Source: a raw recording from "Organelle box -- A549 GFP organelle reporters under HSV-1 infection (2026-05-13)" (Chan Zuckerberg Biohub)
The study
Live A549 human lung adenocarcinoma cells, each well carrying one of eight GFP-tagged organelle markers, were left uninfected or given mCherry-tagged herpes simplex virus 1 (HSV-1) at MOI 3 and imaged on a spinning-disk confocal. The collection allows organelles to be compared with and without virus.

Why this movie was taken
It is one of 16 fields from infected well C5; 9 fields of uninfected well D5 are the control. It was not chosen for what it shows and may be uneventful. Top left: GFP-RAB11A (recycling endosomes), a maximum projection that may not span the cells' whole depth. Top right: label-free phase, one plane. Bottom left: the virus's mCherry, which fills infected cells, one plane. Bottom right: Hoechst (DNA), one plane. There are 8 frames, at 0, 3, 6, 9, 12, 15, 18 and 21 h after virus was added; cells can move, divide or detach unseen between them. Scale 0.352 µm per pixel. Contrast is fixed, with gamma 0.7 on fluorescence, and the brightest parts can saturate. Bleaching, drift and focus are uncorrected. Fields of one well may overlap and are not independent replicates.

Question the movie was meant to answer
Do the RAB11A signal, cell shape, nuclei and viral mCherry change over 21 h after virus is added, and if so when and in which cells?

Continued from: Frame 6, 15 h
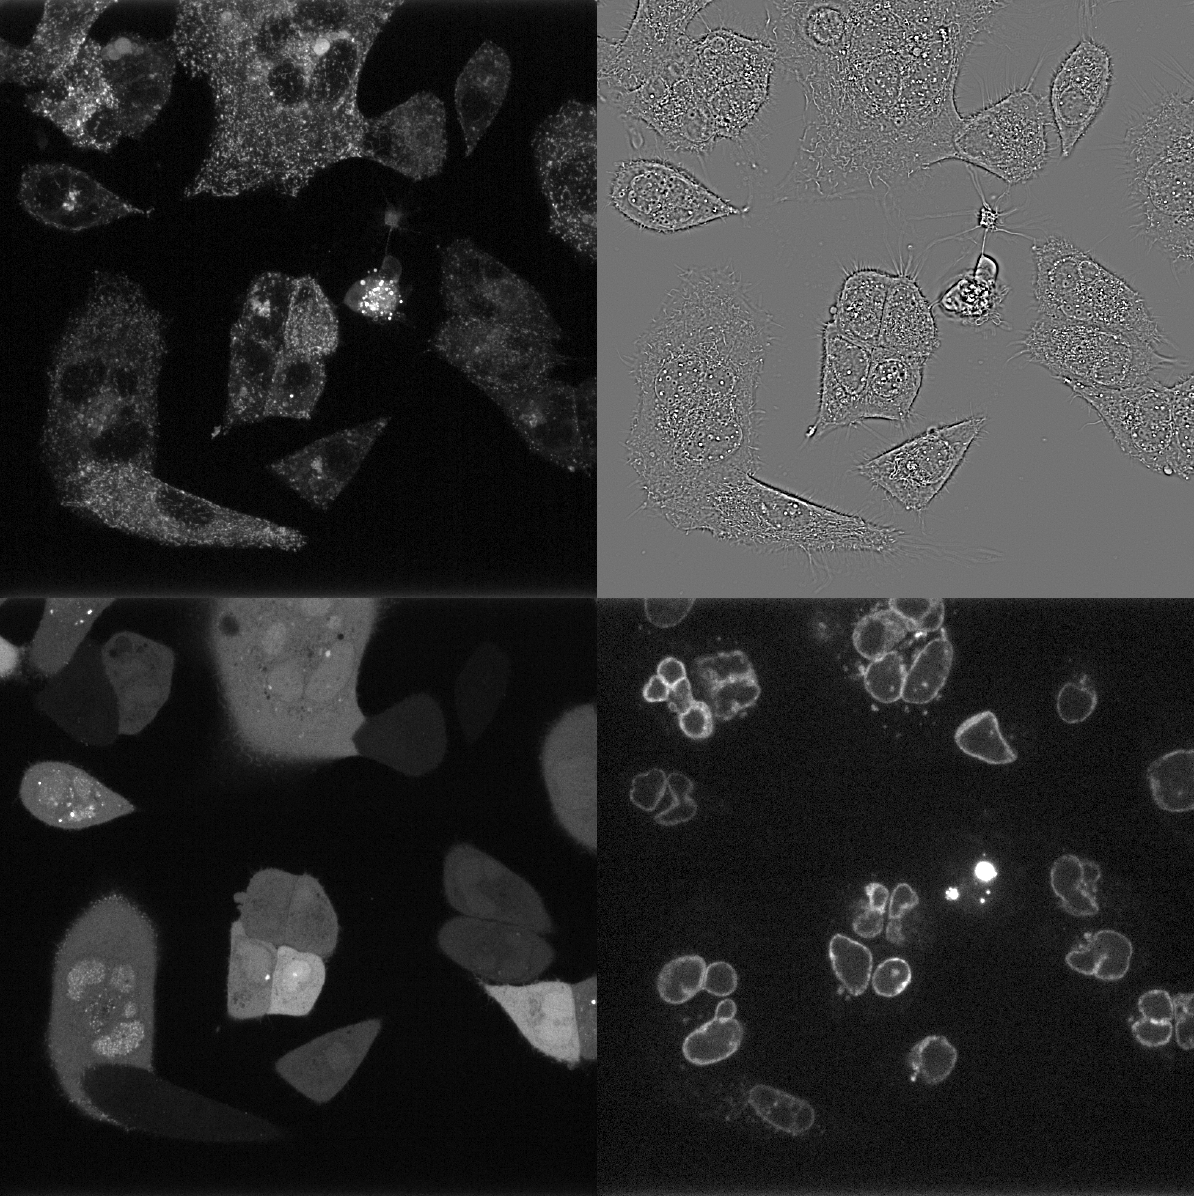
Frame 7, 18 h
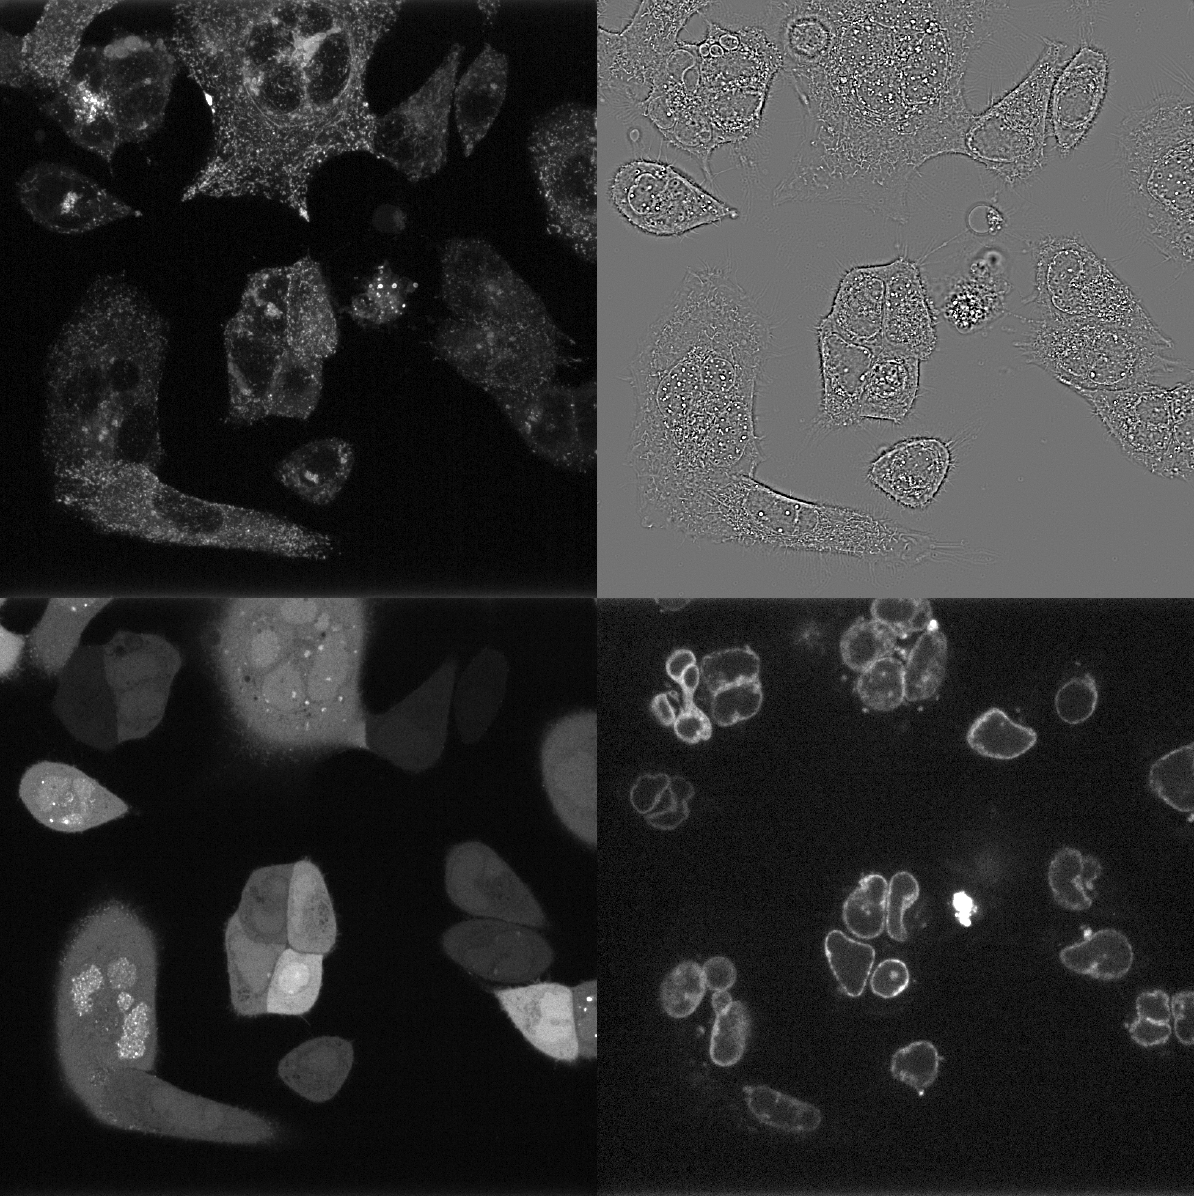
Infection is deepening in cells that remain largely attached. The last holdout, the lower spindle cell, has risen from barely detectable mCherry to nearly the level of the large left-hand cell it touches. Its own late expression probably explains this; cytoplasmic mixing is possible, although its denser RAB11A still sets it apart. The upper two central cells, similar at 15 h, now differ sharply in mCherry across their border, further weakening the case for fusion there.

The left-hand cell's nuclei hold brighter, coarser mCherry granules, while the upper multinucleate sheet has more cytoplasmic puncta. Tagged viral structures and aggregates remain indistinguishable.

The clearest RAB11A change is in the faintly infected upper-left cell with small nuclei: dispersed puncta have collapsed into one cluster between the nuclei, the densest patch rising from about 15% to 29% of its signal. RAB11A also gathers between the upper sheet's nuclei, with fine strands curving around them, as its margin draws into concave arcs. The triangular cell keeps its focus while contracting into an oval; the focus formed while that cell was spread, so contraction did not create it. Altered recycling is the likelier cause. Other infected cells remain dispersed. The earlier dead cell is breaking up and losing RAB11A signal.

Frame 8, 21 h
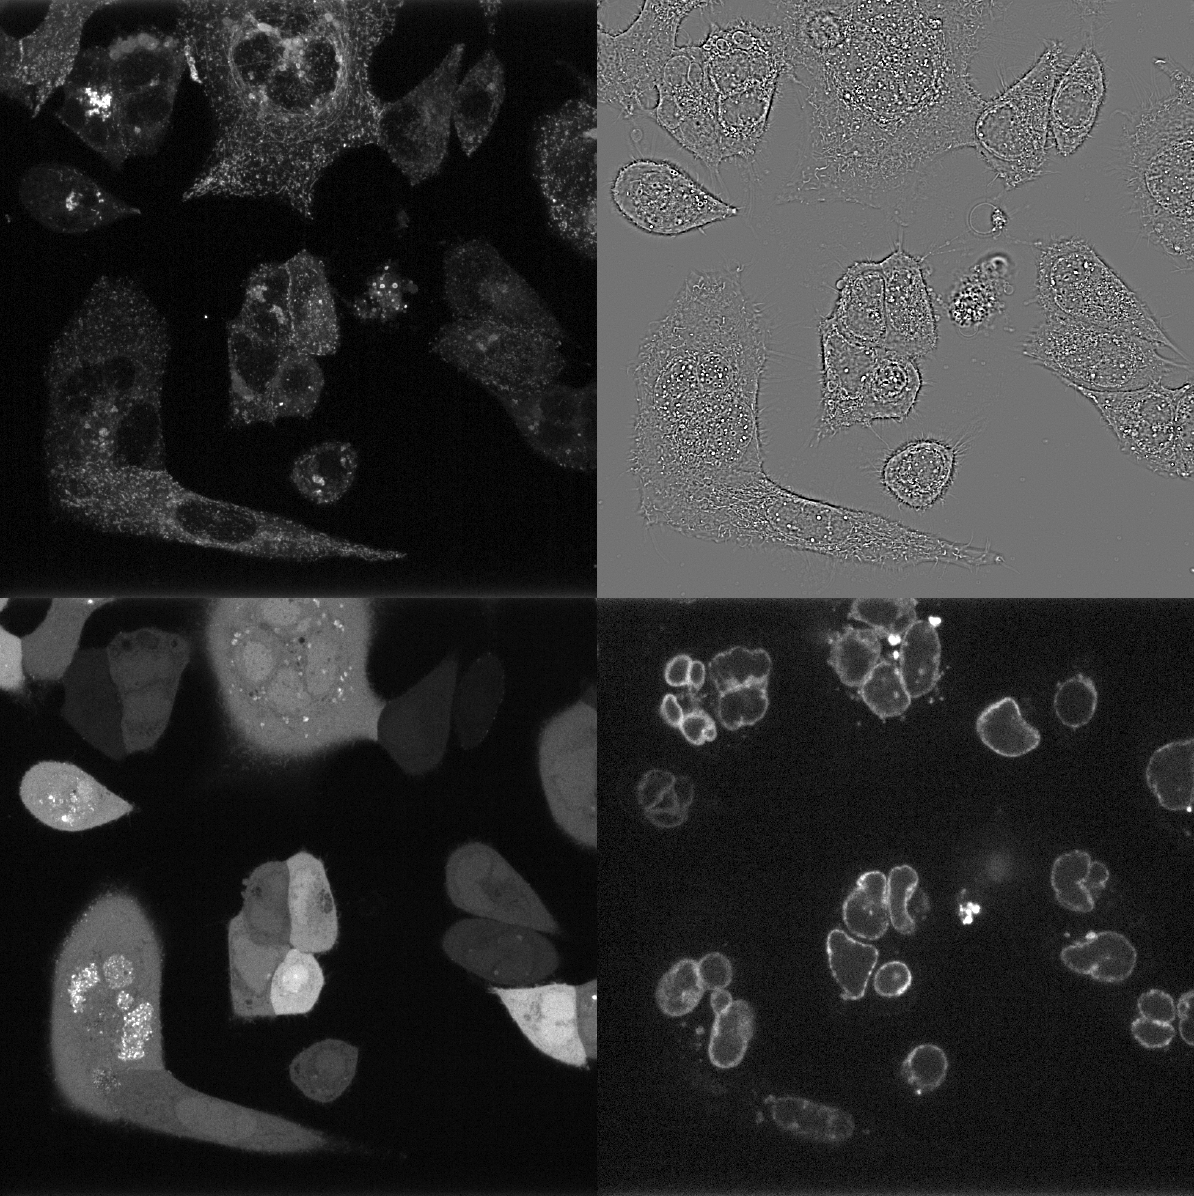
Infection keeps maturing without general cell loss: the mCherry-positive cells remain attached at 21 h, and the late-infected spindle cell has a longer tail, which suggests that it can still remodel its cytoskeleton. Its mCherry still steps, modestly, at the large left-hand cell's border, arguing against free cytoplasmic mixing.

The left-hand cell's nuclear granules have brightened further, while the upper multinucleate sheet has gained mCherry puncta around its nuclear cluster. Its RAB11A also forms a stronger perinuclear ring of fine concentric strands in that region. Recycling membranes may be gathering where virus is assembled, but aggregates could collect there too, and coarse proximity does not show association.

RAB11A has become still more compact between the small nuclei of the faintly infected upper-left cell, where one patch now holds about 42% of the signal. The oval cell keeps its main focus, with several smaller spots, as it rounds further. The tapered cell keeps a focus at nearly constant area, so contraction does not explain all foci, and their strength does not follow mCherry level. Uninfected cells at 21 h still carry foci, but broader and softer ones, and cover most of their field. Infection therefore probably tightens this compartment in some cells, although only one well of each kind was compared.

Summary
HSV-1 takes over the nucleus while the cells contract and, in some, recycling endosomes gather. RAB11A endosomes normally return cargo to the plasma membrane. At 0 h the flat cells had mostly dispersed RAB11A puncta, some with juxtanuclear foci, no detectable mCherry and some already abnormal nuclei. Cells retracted from 3 h, their cover falling from 72% of the field to 39% at 6 h and 34% at 9 h, and one probably died. mCherry appeared at 6 h in a few cells, reached nearly every cell by 12 h and the last, spindle-shaped cell by 15 h. Hoechst shifted from filled nuclei to peripheral rims, first at 6 h and almost everywhere by 15 h, sometimes before strong mCherry. Replication compartments pushing chromatin outward would explain this, as known for HSV-1 (PMC6832731). Some cells respread by 12 h, but cover stayed near 38%; most cells stayed attached to 21 h. From 12 h RAB11A condensed beside nuclei in some cells, and by 21 h it ringed the upper sheet's nuclear cluster. Elsewhere endosomes stayed dispersed, so recycling probably changed cell by cell.

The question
Largely answered. mCherry clearly rises from 6 h, at different times in different cells. Nuclei change clearly: Hoechst rims begin in the earliest expressing central and right-hand cells at 6 h and reach the spindle cell by 15 h, whereas nearly all nuclei in three uninfected fields stayed filled. Shape changes before the reporter: contraction begins by 3 h and only partly reverses, while uninfected cells spread to cover 89–98% of their fields. Contraction also occurs in two other infected fields, so it is probably due to infection, although its degree does not follow mCherry cell by cell. RAB11A changes are late and uneven: foci tighten from 12–15 h in the tapered, upper-left central and triangular cells and from 18 h in the upper-left small-nuclei cell. They do not scale with mCherry. Uninfected cells also have foci, but softer ones without a late rise in compactness. One well of each kind, projection and cell thickness limit the attribution of RAB11A changes. RAB11A and Hoechst signal also fell in uninfected fields, so dimming alone is not a viral effect.

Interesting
1. Cells contracted before mCherry was visible, and only some respread. Uninfected cells did not contract, which makes shared handling stress unlikely; virus entry or early viral proteins remain possible causes. I am confident of the change, moderately of its viral origin. Compare UV-inactivated virus and a block of viral DNA replication, imaging every few minutes.

2. mCherry formed granules in the large left-hand and tapered cells from 9 h, coarsening over several nuclei of the left-hand cell to 21 h, while many bright neighbours stayed smooth. The tagged protein may be collecting on capsid assembly sites, or aggregating. I am confident of the granules but not of their identity. Stain for capsid protein and viral DNA-binding protein, or use correlative electron microscopy.

3. The upper ball and the cell above it became one sheet with a nuclear cluster and continuous mCherry by 12 h, whereas other touching cells kept sharp mCherry steps. This may be local virus-induced fusion, but overlap or pre-existing multinucleation is possible; confidence is low to moderate. Test with a membrane dye, two-colour cell mixing and glycoprotein B-null virus, complemented for entry.

